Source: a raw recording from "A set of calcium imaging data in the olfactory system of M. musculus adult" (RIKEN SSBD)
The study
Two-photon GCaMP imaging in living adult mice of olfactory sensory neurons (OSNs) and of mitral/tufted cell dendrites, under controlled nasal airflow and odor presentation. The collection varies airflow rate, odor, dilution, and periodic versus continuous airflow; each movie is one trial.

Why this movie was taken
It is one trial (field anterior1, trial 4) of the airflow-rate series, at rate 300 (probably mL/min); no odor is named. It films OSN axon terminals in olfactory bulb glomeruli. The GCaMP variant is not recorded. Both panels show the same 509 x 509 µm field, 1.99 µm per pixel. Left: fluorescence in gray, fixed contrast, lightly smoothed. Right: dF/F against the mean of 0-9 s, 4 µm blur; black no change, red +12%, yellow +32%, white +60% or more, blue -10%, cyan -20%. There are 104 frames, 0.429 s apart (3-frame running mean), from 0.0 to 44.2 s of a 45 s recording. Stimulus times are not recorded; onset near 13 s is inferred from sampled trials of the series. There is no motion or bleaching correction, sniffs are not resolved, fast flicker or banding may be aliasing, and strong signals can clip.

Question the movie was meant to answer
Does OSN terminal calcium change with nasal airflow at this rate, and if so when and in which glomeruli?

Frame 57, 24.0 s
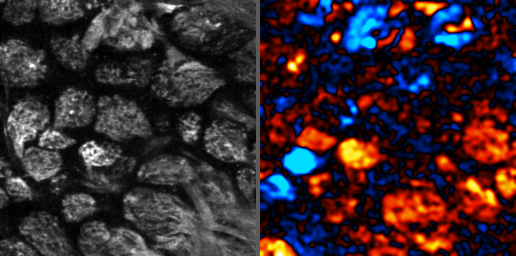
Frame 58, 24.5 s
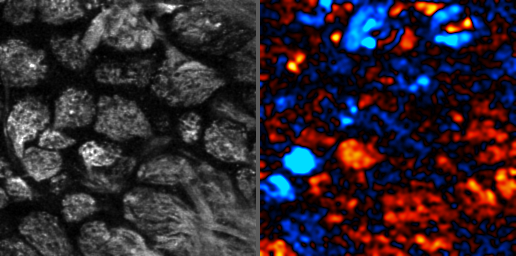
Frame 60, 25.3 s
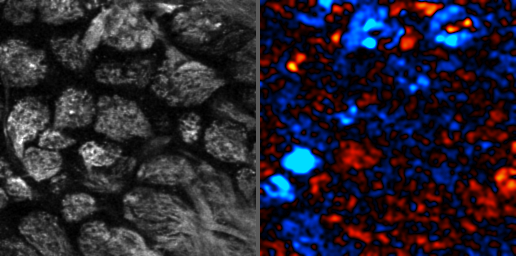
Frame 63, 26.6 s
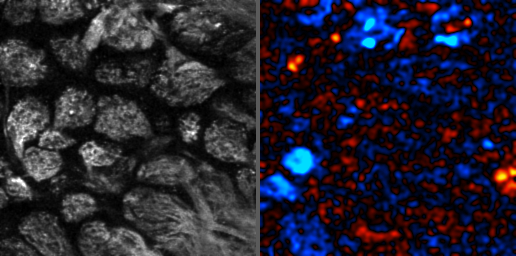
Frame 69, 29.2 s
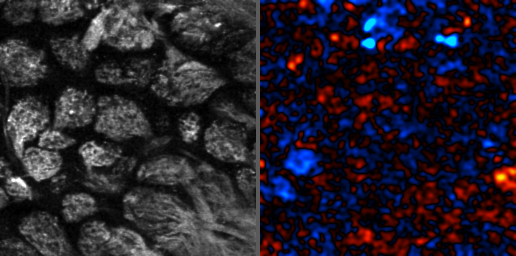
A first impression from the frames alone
Suppression outlasts excitation by many seconds, with a stalled remainder in one island. Seen: excited islands lose most of their rise within about 1-2 s of 23.6 s, but the deep island is still at the display limit then, recovers in stages and holds about 5-7% low at 40.8 s. The three suppressed islands recover at different rates. Established: GCaMP unbinding and calcium clearance are too fast to explain this. Inference: slow return of ambient drive, receptor or cAMP-pathway recovery, or lingering metabotropic inhibition. The small late residue could still be local bleaching or focus.

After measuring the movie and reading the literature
Airflow dims some smell inputs; recovery is slow
When air flows through a mouse's nose, two clusters of smell-input endings dim and then take several seconds to recover, longer than the largest brightened clusters, although some smaller brightened patches are slow as well.

The claim is that dimming of olfactory sensory inputs outlasts brightening after airflow. It holds for two of the three named islands, but with an important limit: slow recovery is not unique to suppression. In an unbiased search of the main movie, all 5 suppressed areas keep 61-80% of their change two seconds after 23.6 s. Of 12 excited areas, 6 keep 17% or less, but 5 keep 42-62%. In the rate-200 trial the suppressed areas keep 45-94%; 5 of 12 excited areas keep 21% or less and 7 keep 35-66%. The slow excited areas are mostly small and many lie among fixed mixed patches in the top field.

The deep and left-edge islands are the sound cases. They keep 61% and 62% at two seconds, and 56% and 45% in the second trial. Fitted recovery takes 3-5 s against about 1 s or less for four large excited islands. Their onset is slow as well, so this is a slow process both ways and not only an after-effect. Fine texture persists while dimming by the same factor as overall brightness, which argues against refocus, and the deep island's drop ends at its border. Frame averaging treats all islands alike, and raw traces give even slower recovery.

The upper lobe does not repeat. Recovery is smooth, not staged. The late remainder in the deep island exceeds most tile-sized variation in the main movie, but other patches have residues as large and it is weak in the second trial.

The cause is untested. The simplest inference is a slow fall and return of tonic drive to particular receptor types, perhaps as air flushes ligand from the mucus. The slow excited patches, if neural, would fit slow ligand movement better than a special inhibitory mechanism. Inhibition within the bulb, receptor-pathway recovery and blood-volume change remain open. Recovery here is a rise in fluorescence, so the first reader's appeal to indicator unbinding is misplaced; what matters is that other islands follow changes within a second or two.

Everything comes from two trials of one field, with no zero-flow control. The record has no paper text, and the probable source could not be opened. The nearest paper opened, PMC7335155, already notes inhibitory responses of these inputs to odors. What may remain new is the slow time course under airflow, in two islands. Cleaned air, a reference marker, varied duration and cell-body imaging would decide.

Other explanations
1. Presynaptic GABA-B or dopamine D2 inhibition (about 20%). For: a seconds-long metabotropic course is plausible; bright excited islands lie nearby. Against: PMC7335155 cites evidence that GABA-B reduction is largely intraglomerular. Needed, cannot be run: blockers.
2. Receptor or cAMP-pathway recovery within OSNs, or a mechanosensory decrease (about 15%). Needed, cannot be run: cell-body imaging, pathway block.
3. Slow out-of-plane tissue movement or blood-volume change (about 20% for deep and left; the leading reading for mixed top-field patches). For: slow patches of both signs; texture falls to r 0.66 at one suppressed and 0.69 at one excited top-field patch. Against for deep and left: preserved, proportionally scaled texture and a sharp border. Low r alone is not decisive: a fast excited area also falls to 0.72. A blood-volume change could dim proportionally and is not excluded without a reference marker.
4. Slow suppression hidden under excitation elsewhere. For: one weakly driven area (bottom-left) goes from +11 to -11% after offset in main and to -15% in rate 200. Against: fit components trade off (r -0.41, -0.55), and the r=0.72 slow map match includes top-field patches.
5. Bleaching: excluded for the main effect (it recovers; pre-stimulus slope -0.06 %/s against null SD 0.26); not excluded for the last few percent.
6. Processing: the 3-frame mean spans about 1.3 s and acts on all islands alike, so it cannot create a multi-second difference. Clipping of the colour panel was avoided by using the gray panel. Median subtraction speeds the measured recovery; raw values are slower.

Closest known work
Nearest opened: PMC7335155, OSN terminal GCaMP imaging that notes inhibitory responses to odors, easier to detect in glomeruli than in cell bodies. Same: OSN suppression seen in glomeruli. Different: odors at constant carrier flow, no recovery-time comparison in the passages read.
PMC13116878 (opened): basal glomerular activity depends on OSN spiking, airflow and slightly on ambient odor. Different: ratio imaging over long periods, no recovery after airflow in the passages read.
PMC3578271 (opened): odor-inhibited juxtaglomerular cells, a different cell class.
PMC3027679 (opened): deodorized airflow alters mitral/tufted firing in rat, with suppressive respiratory patterns; output cells.
PMC9352350 (opened): OSN odor map; matching passages say nothing on OSN suppression.
PMC7443284 (tried, not open) and Inagaki 2020 (citation only): probably closest, unread.
Left as new: the seconds-slow onset and recovery of airflow-linked dimming in 2 OSN islands, not found in the passages read.

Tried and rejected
Rejected: slow recovery as exclusive to suppression; the upper lobe as a third equal case; staged recovery; the residue as unique to one island; bulk movement and refocus for deep and left; bleaching as main cause; the slow-component map as proof of hidden suppression. Withdrawn from the first version: 'most islands adjacent to excited ones show no drop', which was not counted. Not available: other trials by guessed name.

